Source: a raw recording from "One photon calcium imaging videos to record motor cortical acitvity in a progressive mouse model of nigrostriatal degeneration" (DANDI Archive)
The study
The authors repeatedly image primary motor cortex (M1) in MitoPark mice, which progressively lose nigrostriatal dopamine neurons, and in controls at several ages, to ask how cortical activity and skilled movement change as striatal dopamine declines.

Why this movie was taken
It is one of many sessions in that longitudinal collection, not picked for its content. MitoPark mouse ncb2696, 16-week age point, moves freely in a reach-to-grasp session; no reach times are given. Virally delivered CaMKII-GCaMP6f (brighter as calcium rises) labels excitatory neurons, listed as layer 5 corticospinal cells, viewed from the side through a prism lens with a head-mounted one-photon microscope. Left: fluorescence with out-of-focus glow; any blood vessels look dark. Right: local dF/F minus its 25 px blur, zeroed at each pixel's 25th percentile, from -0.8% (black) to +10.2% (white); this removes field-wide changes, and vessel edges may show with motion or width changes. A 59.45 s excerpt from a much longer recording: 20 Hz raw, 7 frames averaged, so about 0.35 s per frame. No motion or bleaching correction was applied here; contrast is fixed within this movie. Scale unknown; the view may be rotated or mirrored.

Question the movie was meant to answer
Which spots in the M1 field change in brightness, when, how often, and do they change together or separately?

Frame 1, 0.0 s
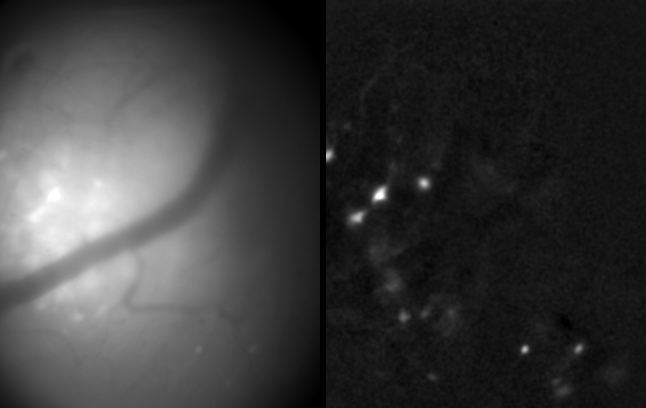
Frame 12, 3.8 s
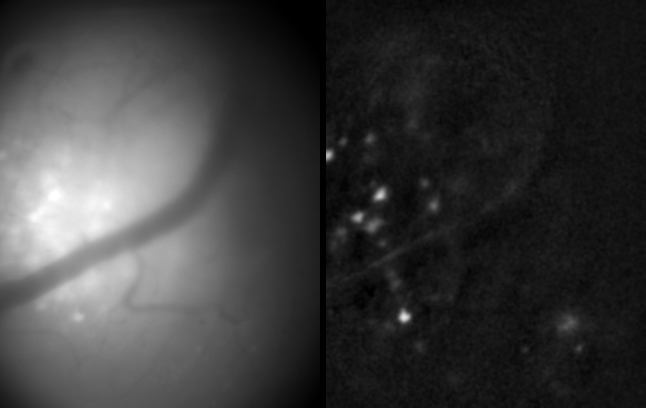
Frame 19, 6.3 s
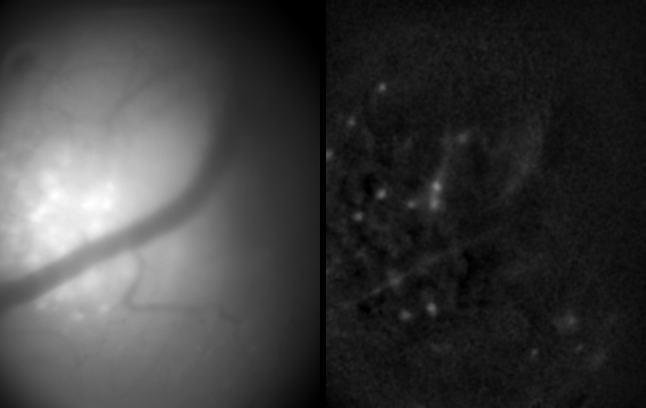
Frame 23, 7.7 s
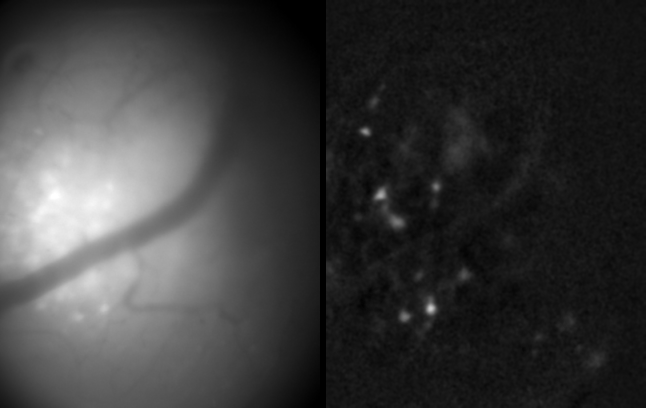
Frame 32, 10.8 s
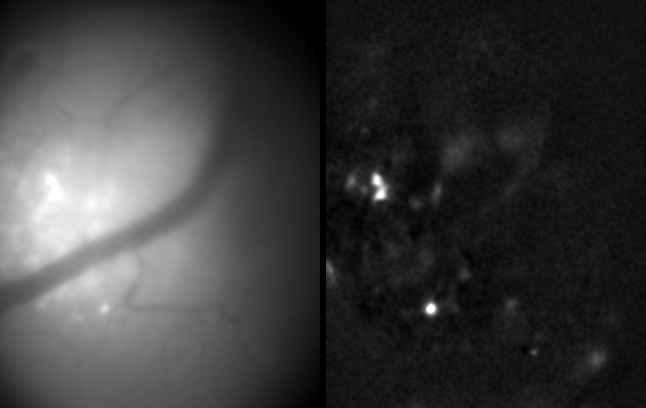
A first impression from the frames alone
Two distant neurons seem to share active epochs and a pause of many seconds. Seen: both sites are bright at 0.0 s. Both are below their usual level in overlapping periods (the far one by about 10-11 s, both by 13.3 s, to about 20 s). Both return at about 21-24.5 s, and both are active again near 42 s and at 50-52.5 s. The far cell's strong bout at 32 s and the middle cell's peak at 38.8 s do not match, so the coupling would be partial. Inference: the two may belong to one slowly modulated subnetwork with separate spike bouts inside it. The notes' synchrony test used one-second onset windows and could miss sharing over several seconds. Their separation makes optical overlap unlikely. Caveats: about 110 sites give thousands of pairs, so one good match can arise by chance, and a slow focus drift could dim both static somata. However, both cells are bright at 24.5 s while the vessels are still dark, which one focus change explains poorly.

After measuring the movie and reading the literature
Two distant neurons overlap, link not established
Two well-separated motor cortex neurons really do go quiet together and often brighten together in this one minute, but 49 of the other 2141 distant pairs match at least about as well, roughly 30-48 would do so by chance, and the link was not seen in the one other recording of the same two spots.

The decisive test, the same pair in the rest of this session, cannot be run here. The one outside test, the same mouse at 14 weeks, came out against a link but is weak.

What is seen: two neurons 124 px apart were bright together, quiet together, then bright together again. In raw fluorescence A makes calcium rises until 7.7 s and B only decays from an event before the clip. Both fall to a flat floor, and both rise at 21.0 s. A is rising at 5 of B's 6 rises; B's at 30.4 s and A's at 37-38 s are private. Their correlation is 0.63. Regressing out shift, field brightness, vessel contrast and trend leaves 0.61, and other cells near each site brighten in the pause, which defocus would not allow.

One slowly modulated subnetwork is not supported. Each cell fires few events that decay over 2.5-3.2 s, so a minute holds few independent samples. The pair ranks 50th of 2142 distant pairs. Pairing these cells with cells of other movies, where no relation is possible, predicts 38-48 matches as good. The apparent p of 0.006 is optimistic: about 4% of unrelated cross-movie pairs reach it. None of the pairs passes false-discovery control, and 95% of distant pairs share an onset-free gap at least as long. What coupling exists peaks at 0-1 frame lag, so it is not purely slow.

Some measurements go the other way. Within-movie shifts predict only 21-42 such pairs, and 50 were seen. For A and B in particular a best partner this good has chance p of 0.01 and 0.04 (0.03 and 0.13 on rises), and they are each other's best partner on most measures. With 77 cells to look at, that is expected about once to three times (inference), but weak common drive is likely in part.

At 14 weeks the vessels and neighbouring cells, including both of these, can be matched. The two are unrelated there (r = -0.30, p = 0.80), but A has a single bout.

The source paper (PMC13252005) already computes pairwise correlations and reports no MitoPark difference. Distance-independent coactivation of motor cortex projection neurons is published in macaques (PMC12192352) and in mouse corticospinal slices (PMC6757377).

Shown: the overlap, its independence from measured focus and motion, its ordinary rank. Inferred: mainly chance and selection (about 60%) or shared drive to many cells (about 30%). Cause, cell type and relation to reaching are untested, and nothing here bears on dopamine loss.

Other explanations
1. Common behavioural or arousal drive to many neurons (about 30%): the excess of distant correlations in this movie and the 0-1 frame lag fit; the three other movies, control included, have at least as high a share of correlated distant pairs on raw traces. Untested: no reach times or behaviour video.

2. A stable or state-dependent subnetwork specific to this pair, the first reader's reading (about 7%): best-partner p values are in favour; multiple comparison and the 14-week recording are against. The sharing found peaks at 0-1 frame lag, so it is not purely slow. Untested: the other 19 minutes of this session.

3. Focus, movement or field-wide change (about 3%): r stays 0.61 after regressing shift, field mean, vessel contrast and trend; it falls to 0.42 after also removing the population median and first component, which counts partly in favour of rival 1. Cells near both sites brighten in the pause: (104,308), 28 px from A, peaks about 12 s; (252,348) near B rises at 14.3 s; 33 of 77 sites have an onset at 9-20.9 s.

4. Optical cross-talk: very unlikely at 124 px. Seed maps show two compact somata, and private events exist (B at 30.4 s, A at 37-38 s).

5. Display, averaging, excerpting: the saturated, percentile-zeroed right panel exaggerates 'bright' and 'dark', but the raw left panel gives the same timing. Averaging 7 frames cannot create a 13 s pause, but hides order below 0.35 s. A 59 s excerpt with slow decay can by itself produce a correlation this high between unrelated cells, as the cross-movie null shows.

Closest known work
Nearest: PMC12192352 (opened at passages): one-photon GCaMP6f of macaque M1/SMA projection neurons; synchronous pairs occur at rest and in reaching, unrelated to distance. Same kind of result with more data; differs in species, Jaccard measure, and no dopamine loss. Left as new here: only this one example in one MitoPark mouse, unproven.

PMC6757377 (opened at passages): mouse corticospinal layer 5 neurons in slices; synchrony follows spinal target and does not depend on distance. Differs in being in vitro with identified targets.

PMC8376248 (opened at passages): mouse V1 layer 2/3 ensembles tested with circular shifts; some last weeks, some appear in one session only. Other area and layer; means loss at 14 weeks does not by itself rule out a real link.

PMC13252005 (source, opened at passages): pairwise correlation distributions, unchanged in MitoPark mice.

PMC13331482 (abstract only): intermingled functional subpopulations across mouse sensorimotor cortex during reaching.

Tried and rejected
Focus or movement as cause of the pause. A long shared pause as special: 95% of distant pairs have one at least as long by the same onset detector, which misses weak onsets and so lengthens gaps. Strict onset synchrony, p 0.06-0.19. My own first reliance on p = 0.006 and on '85% chance': recalibrated on shifted and cross-movie pairs and lowered.

Replication at 14 weeks by local image matching (patch correlations 0.68 and 0.52; anchor fit within 1.6 px): sites match, link does not. Identity across weeks is likely, not proven; A has only one bout. Correlation of pair correlations between weeks is inconclusive (0.34 for 10 hand-picked sites; 0.11, p 0.10, for 17 automatic ones).

Not run because the data are not here: the other 19 minutes of the session, demixed (CNMF-E) traces, alignment to reaches. Group comparison not attempted with one control movie. A search on spurious correlation in autocorrelated signals found nothing closer.

